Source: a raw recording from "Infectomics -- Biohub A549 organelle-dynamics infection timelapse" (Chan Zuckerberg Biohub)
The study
Live A549 human lung adenocarcinoma cells carrying fluorescent reporters were imaged in 3D over time on Mantis, a combined label-free and light-sheet microscope, to follow organelles with and without flavivirus infection. With this marker, 30 fields were filmed with Zika virus at MOI 5 (wells A3, A4, B2, B3, B4) and 6 fields uninfected (well A2, no virus or vehicle).

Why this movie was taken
It is one infected field, from well B3, of that collection; it was not chosen for what it shows and may be uneventful. Left panel: fluorescence, green = TOMM20 (mitochondria), magenta = pAL17 (viral infection reporter). Not stated in the record, from general knowledge: such sensors are anchored in the endoplasmic reticulum and move into the nucleus once the viral protease cuts them. Right panel: label-free phase of the same field, one plane. 61 frames, 30 min apart, 5 h to 35 h after infection (taking the archive's 'hours post perturbation' as the first frame); 0.227 µm per pixel. Fluorescence is a projection that may not span the cells' whole depth, shown at fixed contrast with gamma 0.7; the brightest parts can saturate. Bleaching, drift and focus are uncorrected. Infection happened before filming began.

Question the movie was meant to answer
Do the mitochondria, the reporter's brightness and location, and the cells' shape and number change over these 30 h, and if so when and in which cells?

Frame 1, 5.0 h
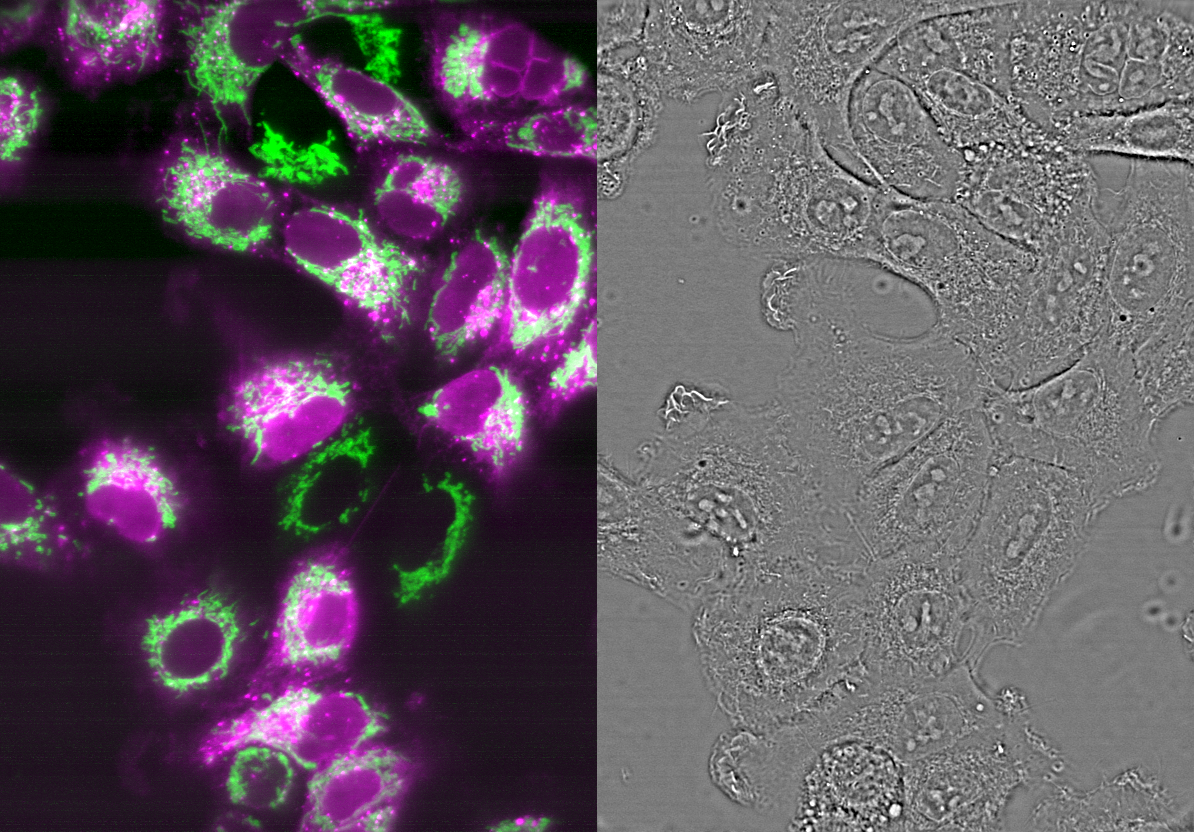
These A549 lung epithelial cells grow as a flat, incomplete sheet, and Zika virus has had five hours to enter them. TOMM20, a receptor of the outer-membrane import machinery, marks the mitochondria, which normally fuse, divide and travel along microtubules. Zika translates its RNA genome at the ER and remodels that membrane into replication sites. Its NS2B-NS3 protease cuts the viral polyprotein, and should also release the pAL17 reporter from its presumed ER anchor so that it enters the nucleus. The movie can therefore test whether mitochondrial or shape changes follow protease activity, cell by cell.

For now the cells look largely healthy: they are spread, with ruffling margins and clear nucleoli, though one near the bottom is compact and coarsely granular. Mitochondria form tubular networks around the nucleus, often gathered on one side, and are densely clumped in a few cells.

Many nuclei already carry diffuse pAL17 signal, alongside perinuclear reporter and puncta. Five hours is early for abundant viral protease, so this is probably baseline leakage or uncut reporter lying over the nucleus in projection, although early cleavage cannot be excluded. Several cells show mitochondria but almost no pAL17; they probably express little reporter, so its absence cannot mark them as uninfected. Later rises within each nucleus will be more informative.

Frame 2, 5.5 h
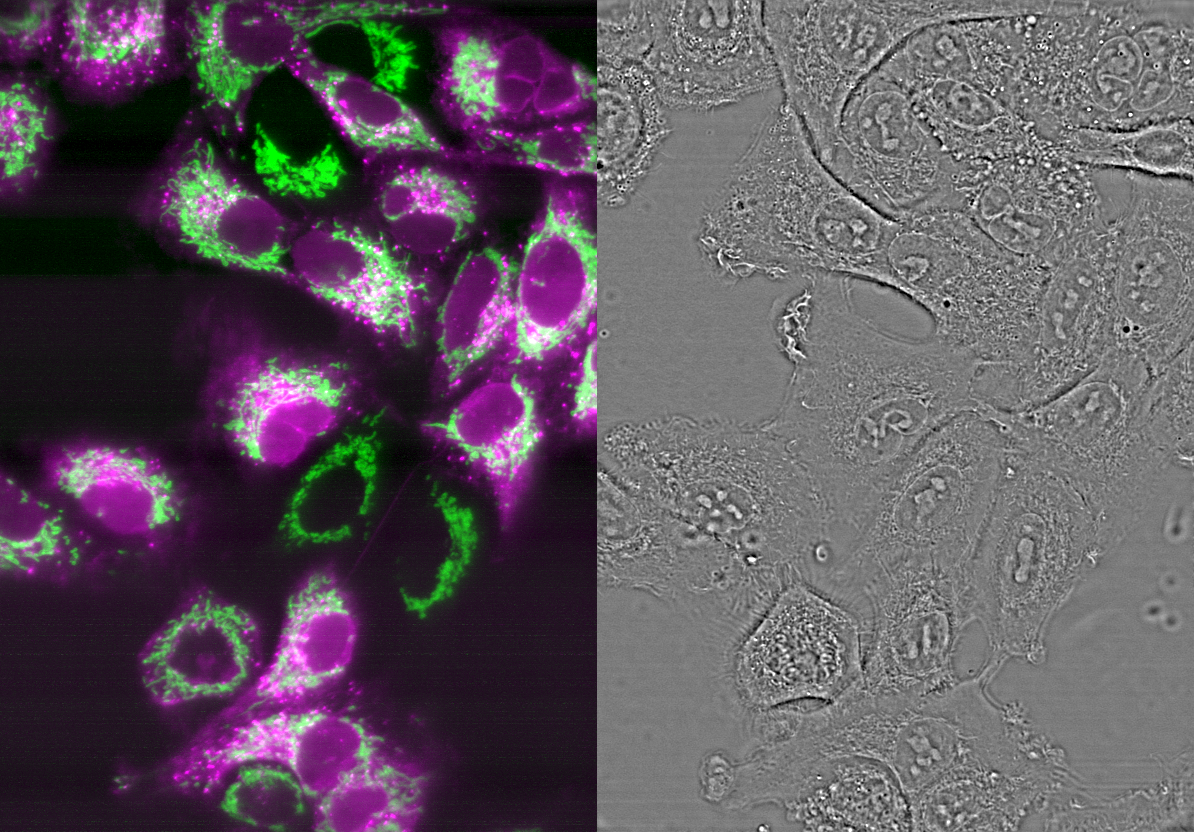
One cell at the lower left has pulled in its spread margins and become compact and coarsely granular. Losing adhesion and contracting its cortex would make it thicker, and its TOMM20 ring has loosened without breaking into obvious fragments. It could be rounding for mitosis, or contracting under stress; separated chromosomes or renewed spreading would settle this. It carries little pAL17, so the reporter cannot link the change to infection. The bottom cell noted earlier remains compact.

Elsewhere the cells are actively motile: an upper cell has extended a broad, ruffled lamella, and the gap beneath it has narrowed, consistent with actin-driven spreading. Mitochondria shift around the nuclei but stay largely tubular. One nucleus now shows a clear seam, probably a fold or lobe turned into view.

Nuclear pAL17 shows no consistent rise and the puncta persist, so there is no sign yet of a protease-driven surge. This fits the baseline reading but does not rule out low activity.

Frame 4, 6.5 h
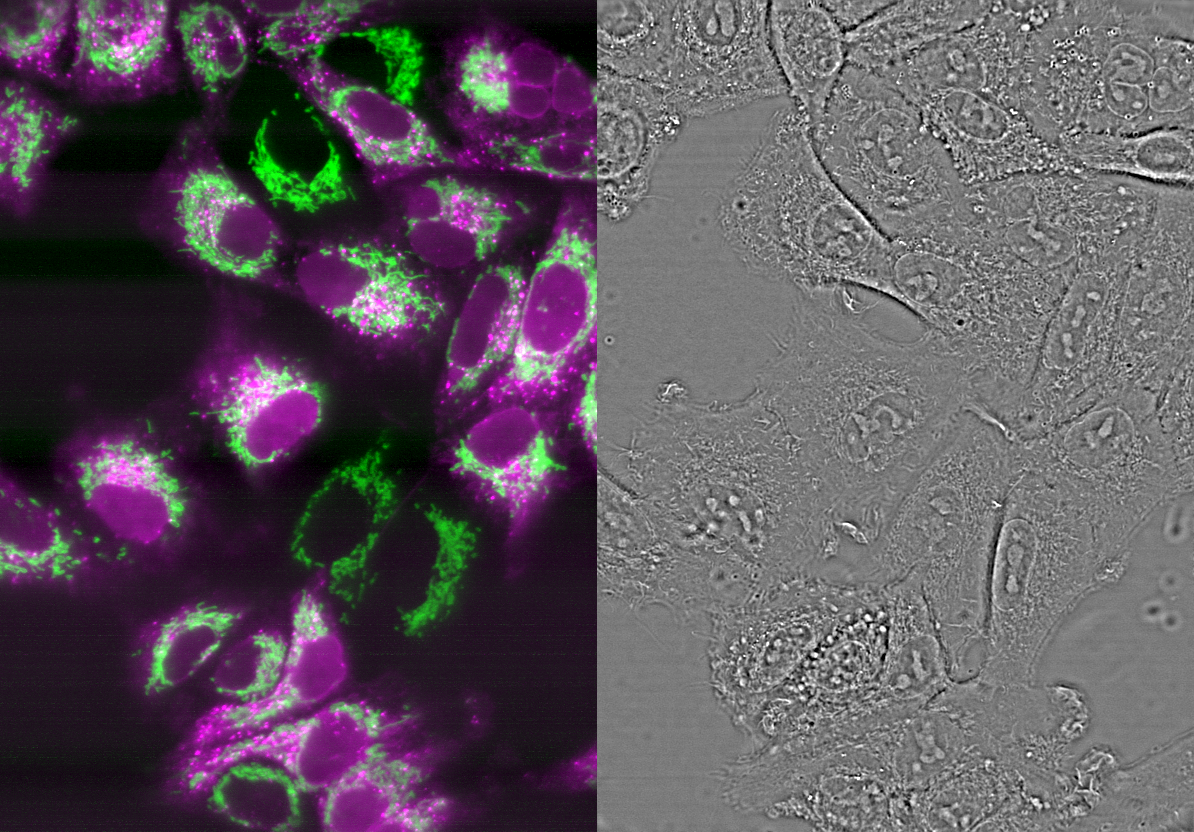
The lower-left cell that contracted has most likely divided, so its rounding was probably mitotic rather than stress. By 6.0 h it had become two unequal bodies, one still domed. Now two nuclei lie side by side, each beside its own TOMM20 crescent, and both cells are spreading again. Separated chromosomes were never caught, so this rests on one cell becoming two. Its mitochondria were shared between the pair.

A cell at the upper edge probably did the same. At 6.0 h it domed up, its clear nuclear area vanished, and TOMM20 and pAL17 puncta scattered through it. Now a small, narrow cell with a nucleus sits there, with a likely sister alongside. Its nuclear pAL17 is dimmer than before; nuclear envelope breakdown would release soluble reporter, so mitosis can reset this readout regardless of protease activity.

Elsewhere mitochondria remain tubular and nuclear pAL17 shows no general rise. The seamed nucleus is again a smooth oval, favouring a transient fold. Infection is not visibly blocking division yet, though these cells' infection status is unknown.

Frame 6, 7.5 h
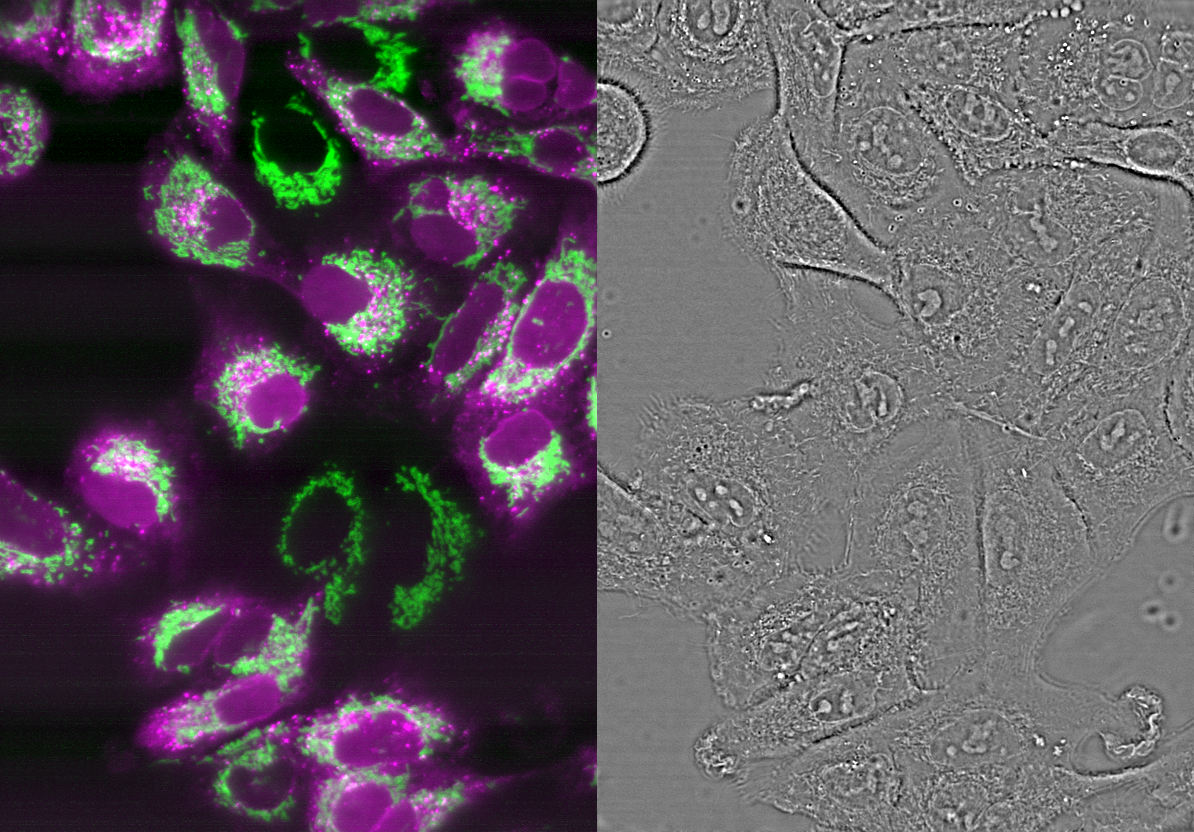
A cell at the left edge has now rounded up, probably entering mitosis: it was spread at 6.5 h, its margin had drawn in by 7.0 h, and it is now a sharply bordered sphere with TOMM20 and pAL17 puncta scattered through it and no distinct nucleus. Detachment under stress is the alternative; two daughters would settle it.

The lower-left daughters have flattened further and show clear nucleoli, as expected after mitotic exit. Diffuse pAL17 over their nuclei looks slightly stronger, which could be reporter re-entering rebuilt nuclei or overlap from their brighter neighbour, which has swung beneath them. The narrow cell at the upper edge is elongating.

In the two central cells with little pAL17, mitochondria look shorter and more beaded, suggesting mild fission, although focus could contribute. Neighbours keep tubules, so this is not field-wide and cannot be tied to infection. The upper lamella-bearing cell has become thicker-edged and its nucleus indistinct, perhaps early rounding. Nuclear pAL17 shows no general rise.

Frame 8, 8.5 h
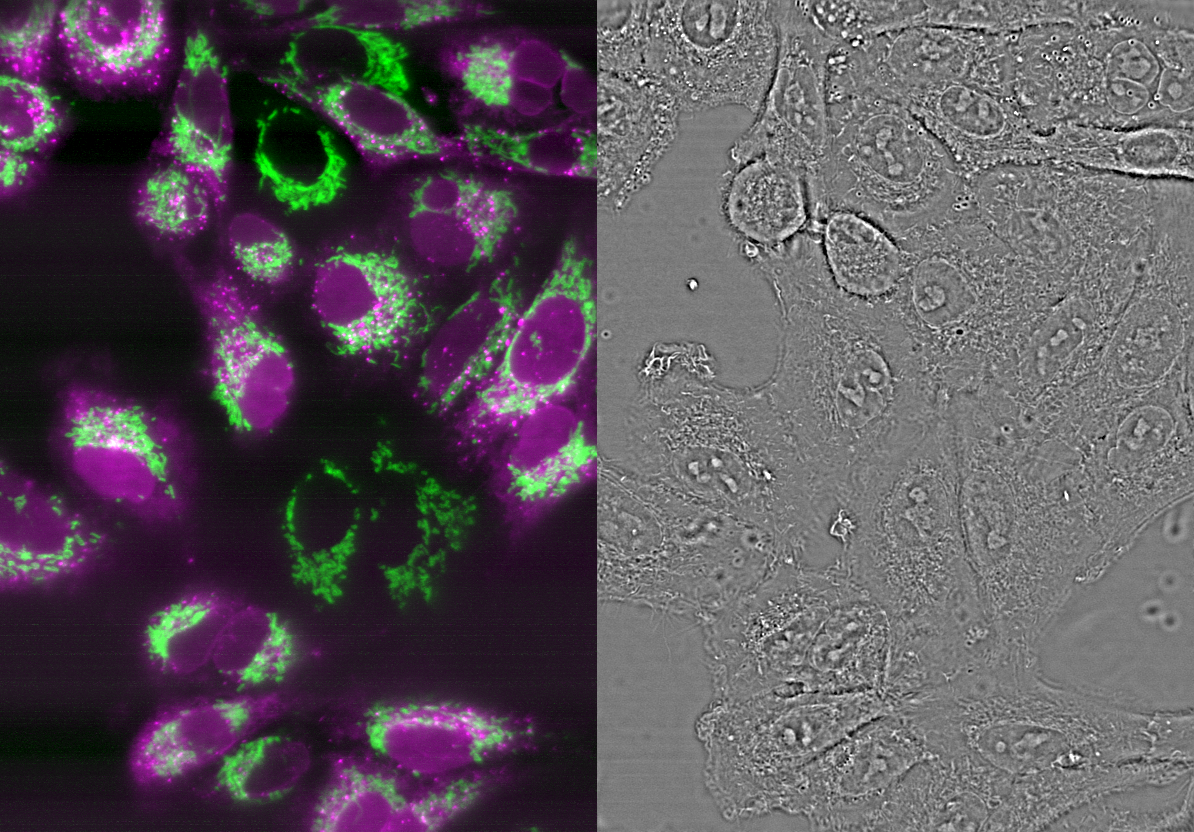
The upper lamella-bearing cell has divided, confirming that its thickened edge was early rounding. It still had a pAL17-positive nucleus at 7.5 h. By 8.0 h it had rounded and pinched into two lobes, the cleavage furrow marking an actomyosin ring at work, and TOMM20 was shared between both. Now two domed daughters remain joined by a thin bridge, probably the midbody before abscission. The lower daughter shows diffuse pAL17 in a nucleus-like area again, while its sister shows no clear nucleus. This fits dispersal at envelope breakdown followed by re-import, without needing viral protease.

The left-edge sphere has flattened again, with TOMM20 around one nucleus and a second cluster beneath it, so it too probably divided, though the field edge hides part of it.

In the two central low-reporter cells, mitochondria stay short and are now more loosely spread, making a focus artefact less likely. Elsewhere they remain mostly tubular, and nuclear pAL17 shows no general rise.

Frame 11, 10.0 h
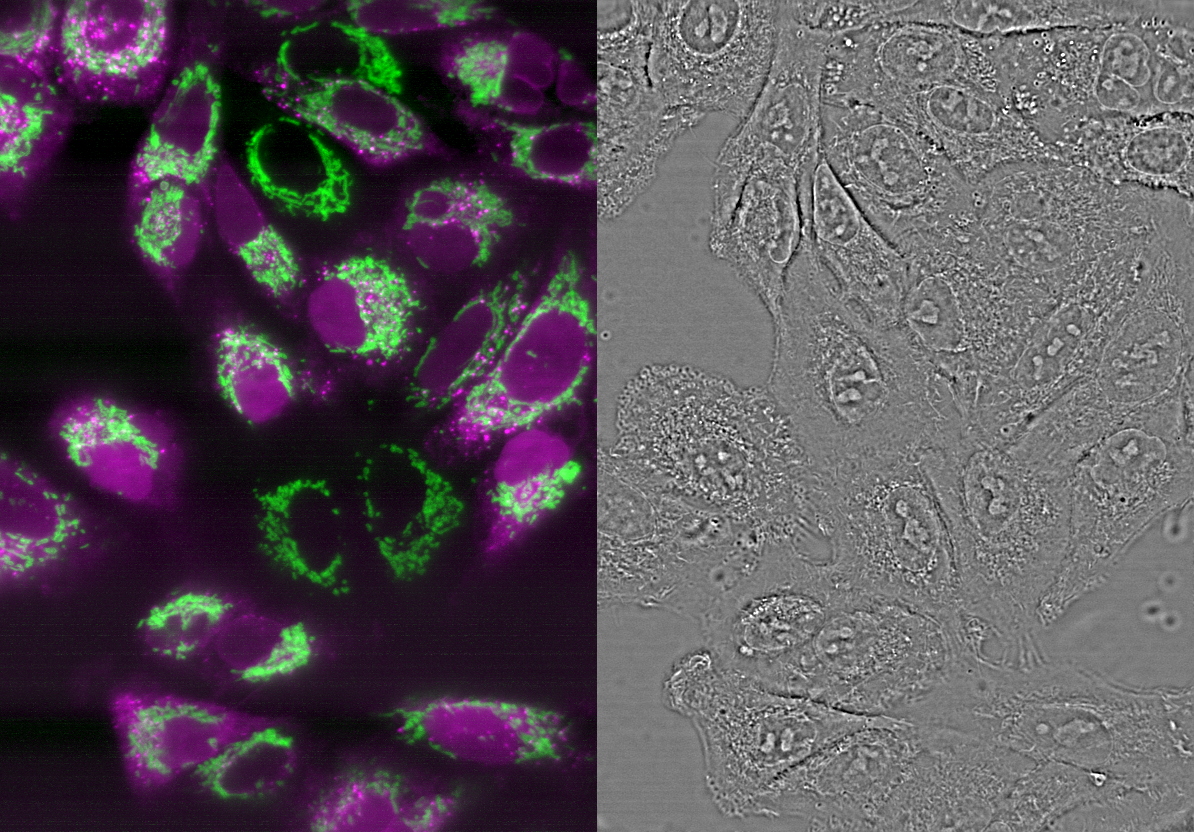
The upper daughters have completed mitotic exit. At 9.0 h the thin bridge still joined them, but both had already regained nuclei filled with diffuse pAL17. They have since flattened and elongated, with clear nuclei and TOMM20 gathered beside or over them, and the bridge is no longer visible, so abscission has probably occurred. Return of the nuclear signal within about an hour, in both sisters, supports re-import of already soluble reporter rather than new cleavage.

The left-hand cell beside the gap has lost its ruffled protrusion and, since 9.0 h, become a broad, coarsely granular oval with thin fibres at its edge. It keeps a nucleus with nucleoli, so this is reorganised adhesion or early stress rather than mitosis. Its nucleus, and that of a contracting cell at the right edge, look somewhat brighter in pAL17; thickening could explain this as well as protease.

The two central low-reporter cells still hold short, separate mitochondria, so their fission-like state persists without spreading field-wide.

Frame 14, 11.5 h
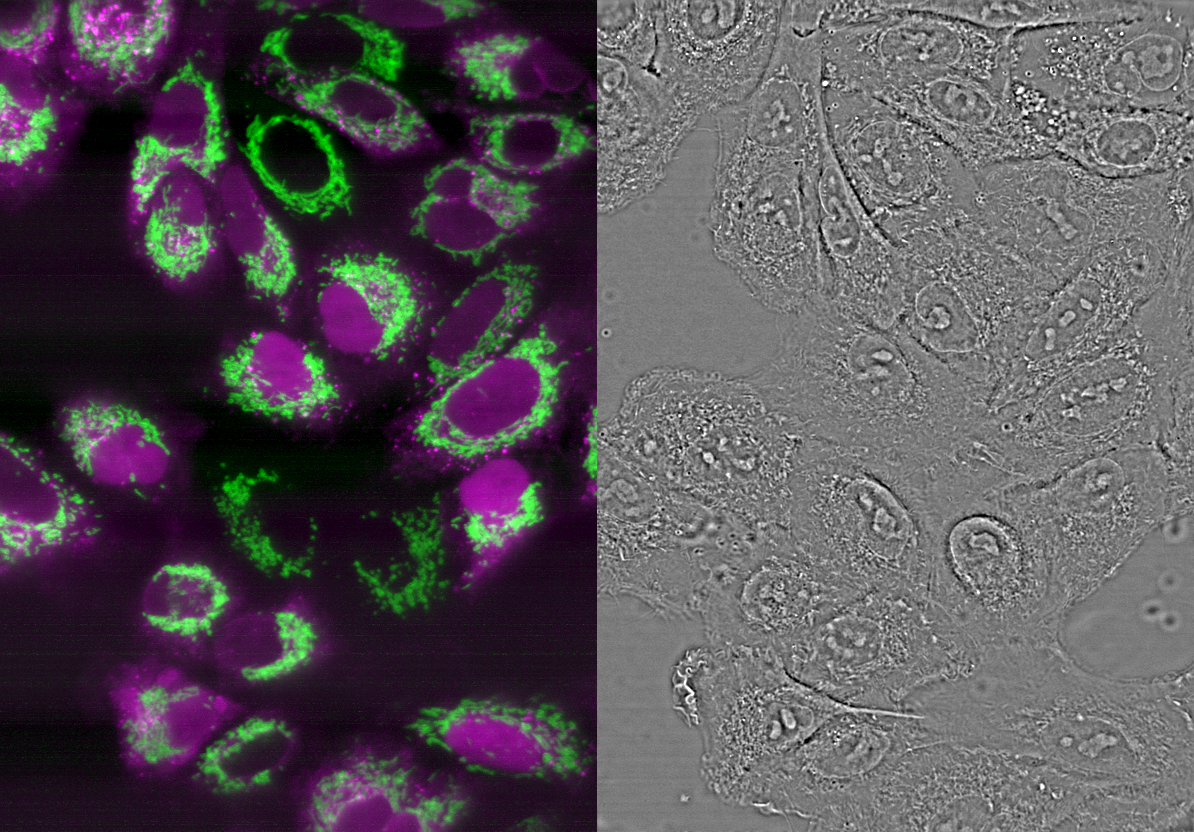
The right-hand of the two central low-reporter cells is now contracting, most likely rounding for mitosis. It was flat at 10.5 h, had a sharp domed border by 11.0 h, and is more compact at 11.5 h, though a nucleus with nucleoli still seems visible, so the envelope has probably not broken down. Its short mitochondria look dimmer and blurrier, as expected if they lift out of focus. If it divides, some of its earlier fission could have been pre-mitotic, but its neighbour has not rounded; stress contraction remains possible.

Nuclear pAL17 has begun to rise in some cells. At the right, the contracting cell has withdrawn its trailing tail, enlarging the gap below, and its nuclear signal is up by roughly 40% since 10.0 h. The central nucleus is up by about a fifth, and the one left of centre, now encircled by TOMM20, by about a tenth. Uninfected nuclei show no such rise over these hours, so early protease release and import is plausible, although thickening could concentrate the signal in the contracting cell. Other nuclei, including that of the granular left-hand cell, show no clear rise. Thinning of the cytoplasmic pAL17 puncta is less telling, because uninfected wells lose them too, presumably through bleaching.

Just above the contracting cell, a large cell's mitochondria have gathered from a long tail into a ring around the nucleus.

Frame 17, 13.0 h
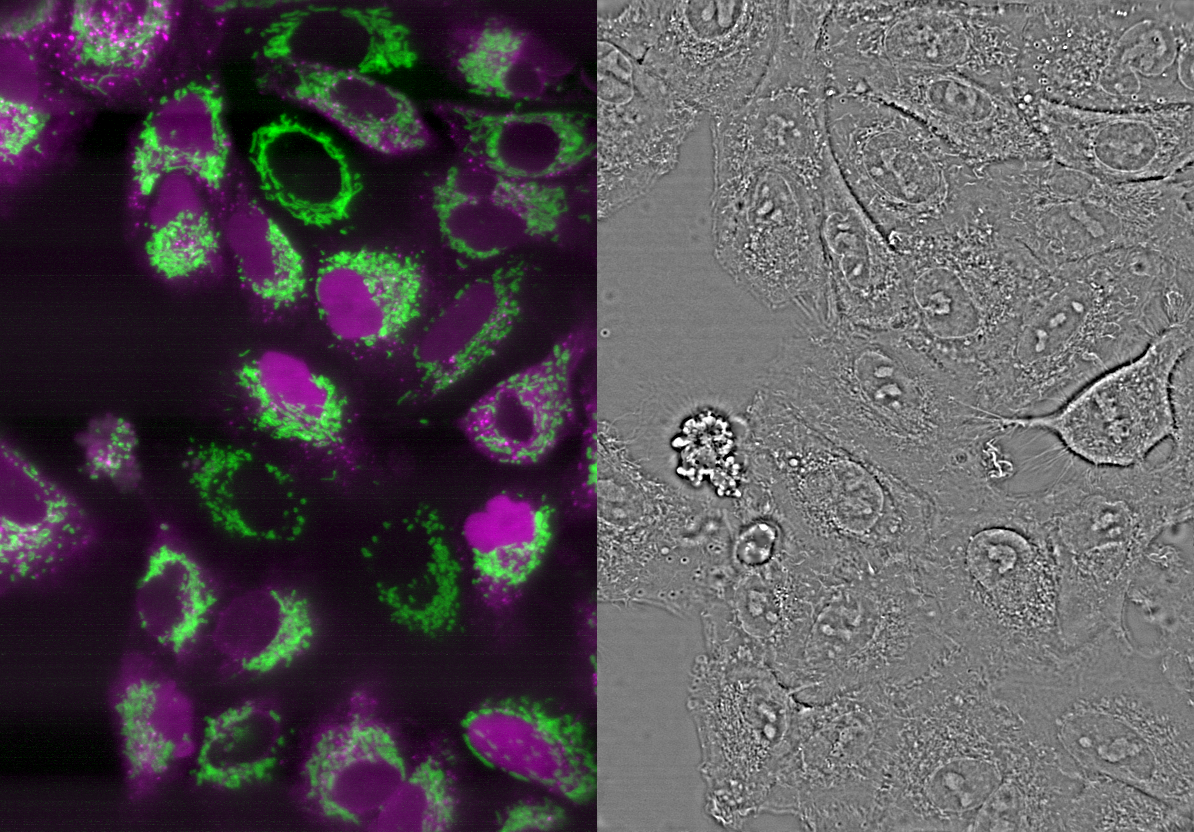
The granular left-hand cell beside the gap has died, probably by apoptosis. At 12.0 h it was still flat, with a slightly lobed, pAL17-positive nucleus. Thirty minutes later it had collapsed into a cluster of blebs, and it is now smaller, with its TOMM20 clumped, its nuclear reporter gone and a rounded body, probably a fragment, nearby. Its earlier change in shape was therefore probably stress. Viral causation is plausible but unproven, since its nuclear pAL17 never clearly surged.

The large right-hand cell lost most of its nuclear pAL17 by 12.5 h, then contracted onto retraction fibres with reporter puncta scattered among its mitochondria. This order suits mitotic entry, with the envelope opening before full rounding, though stress remains possible.

Just below, the strongly pAL17-positive nucleus has become distinctly lobed. In other human cells, Zika gathers the ER into a compact compartment beside the nucleus, which bends into a bean shape against it (PMC8699624), so this is a candidate infected cell.

The low-reporter cell that contracted at 11.5 h has flattened again undivided, with its nucleus intact and mitochondria still fragmented.

